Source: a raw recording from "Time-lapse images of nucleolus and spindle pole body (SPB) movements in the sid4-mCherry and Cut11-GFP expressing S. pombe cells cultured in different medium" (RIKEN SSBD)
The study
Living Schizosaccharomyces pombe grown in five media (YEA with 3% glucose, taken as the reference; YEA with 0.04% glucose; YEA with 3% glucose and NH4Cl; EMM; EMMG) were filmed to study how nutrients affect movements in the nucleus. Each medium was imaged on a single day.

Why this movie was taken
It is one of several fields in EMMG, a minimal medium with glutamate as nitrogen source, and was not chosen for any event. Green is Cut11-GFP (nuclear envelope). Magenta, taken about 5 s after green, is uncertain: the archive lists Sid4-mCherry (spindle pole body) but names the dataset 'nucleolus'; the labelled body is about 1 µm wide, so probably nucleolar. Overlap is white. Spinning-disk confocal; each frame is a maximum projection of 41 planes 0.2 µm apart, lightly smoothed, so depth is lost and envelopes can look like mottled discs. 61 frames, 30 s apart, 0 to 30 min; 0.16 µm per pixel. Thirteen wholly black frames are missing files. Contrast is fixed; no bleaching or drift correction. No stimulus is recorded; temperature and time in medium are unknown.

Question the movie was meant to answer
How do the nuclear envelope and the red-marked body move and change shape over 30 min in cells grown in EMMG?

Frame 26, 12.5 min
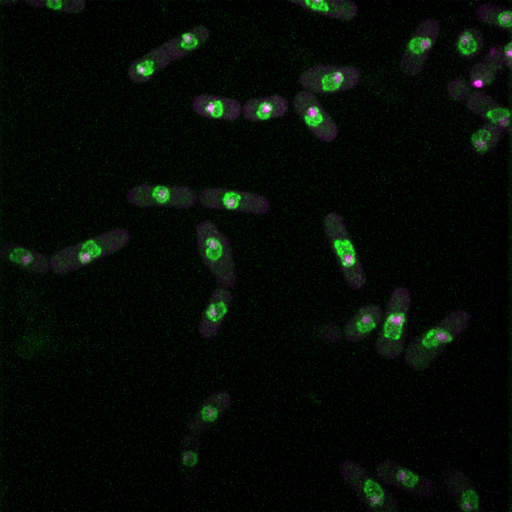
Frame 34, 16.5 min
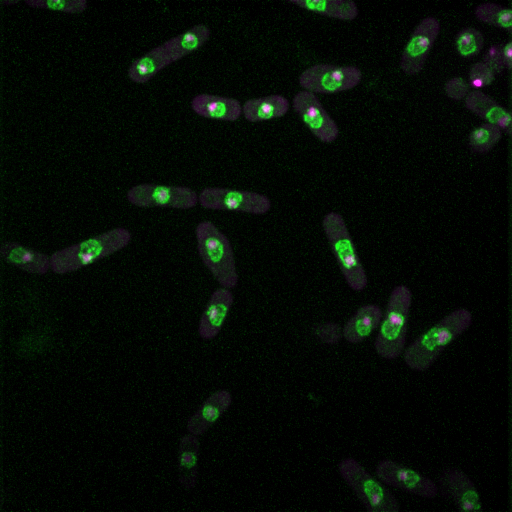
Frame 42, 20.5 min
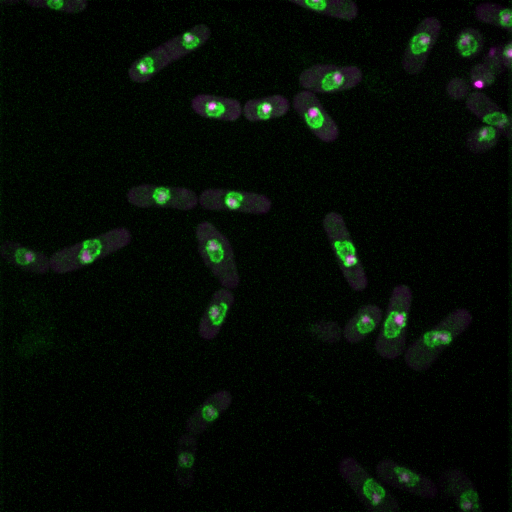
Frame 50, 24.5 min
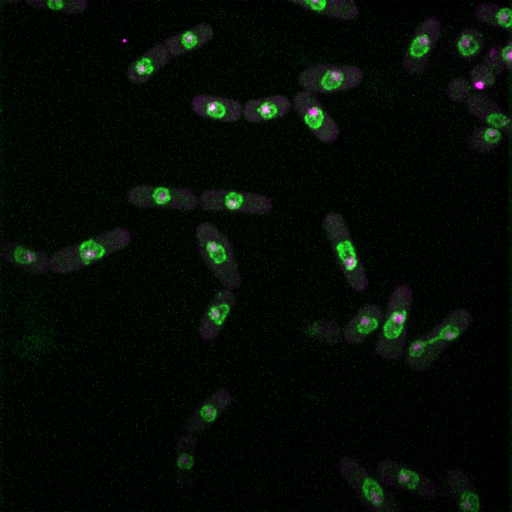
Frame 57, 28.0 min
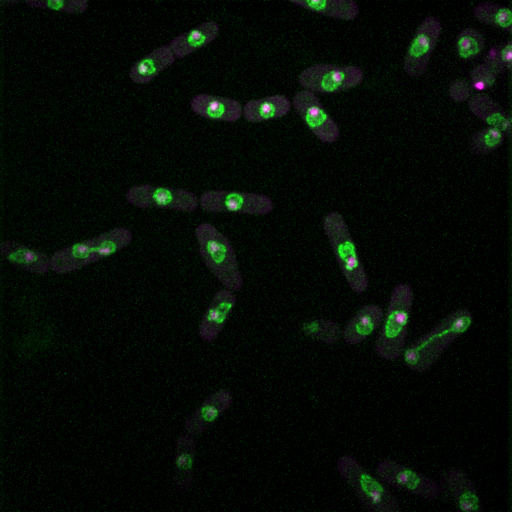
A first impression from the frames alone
Several interphase nuclei are drawn to a point on the side away from the marked body. Seen: three separate nuclei become teardrops whose narrow tip lies opposite the body, and they round up again within a minute or so. Notes mention single cases but do not connect them. Known from other work: the interphase spindle pole body lies far from the nucleolus and anchors microtubules. Inference: the point may be the pole body site, pulled outward when a bundle anchored there reaches across the nucleus and pushes on the far cell tip. Pushing on the near side should flatten or dent the envelope, so a drawn-out tip carries information about force direction. Alternatives are chromatin loading the envelope or a tilted nucleus in projection.

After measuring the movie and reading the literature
Yeast nuclei briefly become pointed at either end
In living fission yeast, resting nuclei are briefly drawn into teardrops; the three described cases are real, but across 149 nuclei points formed about as often at the end holding the magenta body as at the opposite end, and published work already describes similar brief deformations, caused by microtubules, along the length of the cell.

The pole-body explanation cannot be tested here: these movies have no confirmed pole body marker, tubulin label, drug or z stacks. What can be tested is whether nuclei sharpen on the side away from the magenta body.

The teardrops are real in 3 of 3 named nuclei. In the tapered cell a sharp tip appears at frames 32 and 46-47, about 170 degrees from the body, and is blunted by the next imaged frame. The upper rod shows it at frames 43 and 52, the long nucleus at frame 37. Recovery is sometimes slower than a minute: the long nucleus keeps a corner over frames 39-46.

The one-sided rule does not hold. The same upper rod points towards the body side at frame 44 and out of its flank at frame 51. Over six movies, after removing specks and crowded nuclei as far as the mask allows, 149 nuclei gave 1,162 transient tips: 520 within 60 degrees of the body, 455 beyond 120, and few on the flanks. Far tips occurred in 106 nuclei, near tips in 93, both in 79; neither side won overall (p = 0.66). Some results lean the other way: two movies had more far than near tips, and 27 nuclei were far-only against 14 near-only. All five other movies contain both kinds.

Where the body lies well off the cell axis (161 tips, 38 nuclei), tips lean towards the cell axis, and only 14 lie beyond 150 degrees from the body. That lean weakens at a stricter threshold, and these tips peak at 120-150 degrees, which a pole body not exactly antipodal could explain. So cell-axis geometry is the better account, not a proven one.

The likely cause is already in print. With the same envelope label, fluctuations lie along the cell axis, last about as long as microtubule pushes, and vanish when microtubules are depolymerised (PMC4490570). A review adds that they are larger near the spindle pole body (PMC6829894). Only the tally relative to the body is additional. Red signal shows no focus at far tips, weak evidence since the marker is uncertain.

Maximum projection could tilt or hide tips and shift their angles, 30 s sampling with black frames shortens durations, and the natural curvature over the body may raise the near count. The concave flanks of the named teardrops argue against tilt alone. No source paper was found.

Verdict: a real, ordinary deformation, over-generalised from three cases. A confirmed pole body marker, tubulin, 3D stacks and MBC would decide the rest.

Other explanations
(a) First reader: far tips are the pole body site pulled outward by a microtubule bundle. About 30% for at least some far tips; overlaps with the best explanation. Its key tests (pole body marker, tubulin, MBC) cannot be run. For: fluctuations are reported larger near the SPB (PMC6829894); the SPB lies roughly opposite the nucleolus (established knowledge); off-axis 120-150 deg peak and 27 far-only nuclei. Against as a general rule: no overall far bias (p = 0.66) and 79 nuclei with tips on both sides. Red signal: tip minus matched-window control is -1.95 +/- 0.42 grey levels over 106 nuclei, against a body peak of about 73-127, so no red focus at tips; this is weak evidence because the red marker may not be Sid4 at all. My earlier red comparison set a tip maximum against a maximum over a longer contour and was biased; it is superseded.
(b) Static geometry: the body usually sits at one end of an ovoid nucleus, so the other end looks 'opposite'. About 80% that it contributes to the apparent rule. Median-shape subtraction removes permanent shape, not changes in elongation.
(c) Tilt or rotation in the maximum projection. It can create or hide tips and alter their apparent angle. About 15% as the main cause of the three cases; concave flanks in tapered frame 32 and long frame 37 speak against, without z stacks to settle it.
(d) Specks or touching neighbours. They caused some automatic events, not the three named nuclei, whose envelope is continuous by eye.
(e) Early mitosis. Under 5% for these three; none divides by 30 min in the frame sheets.

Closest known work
PMC4490570 (opened) is nearest: Cut11-GFP S. pombe; envelope fluctuations lie along the cell axis, are least on the flanks, last about 90 s and are lost with MBC. Same reporter, geometry and time scale. Differs: 3D contours, drug and tether mutants; no nucleolus reference in the passages read. Left as new: only a tally of tip position relative to the magenta body, which shows no overall side preference.
PMC6829894 (opened): review saying fluctuations are more prominent near the SPB and recover elastically; the first reader's idea without the nucleolus as landmark.
PMC8015250 (opened): cites Tran et al. 2001 for SPB oscillation and microtubule-dependent envelope deformation.
PMC8967992 (opened): pore density is reduced over the nucleolus and around the SPB; not about tips.
PMC1993828 (not opened): vesicle-like nuclear shapes under intranuclear microtubules.

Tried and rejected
- Raw curvature census: dominated by the permanent cap around the body and by oddly shaped nuclei, including one that later divides. Replaced by transient excess.
- Near-body peak made by merging the red mask: rejected, persists with green-only masks.
- Bipolarity made by specks or crowding: rejected, persists after cleaning.
- My earlier wording that near tips are 'at least as common' in general: narrowed to 'about as common', because two movies and the per-nucleus counts lean far.
- Red spot at far tips: none in a matched-window test.
- Local green change at far tips: tip/control 1.01-1.10, no marked change; flank values ranged 0.72-1.07.
- EMMG specificity: rejected; YEA and EMM show both kinds of tip.

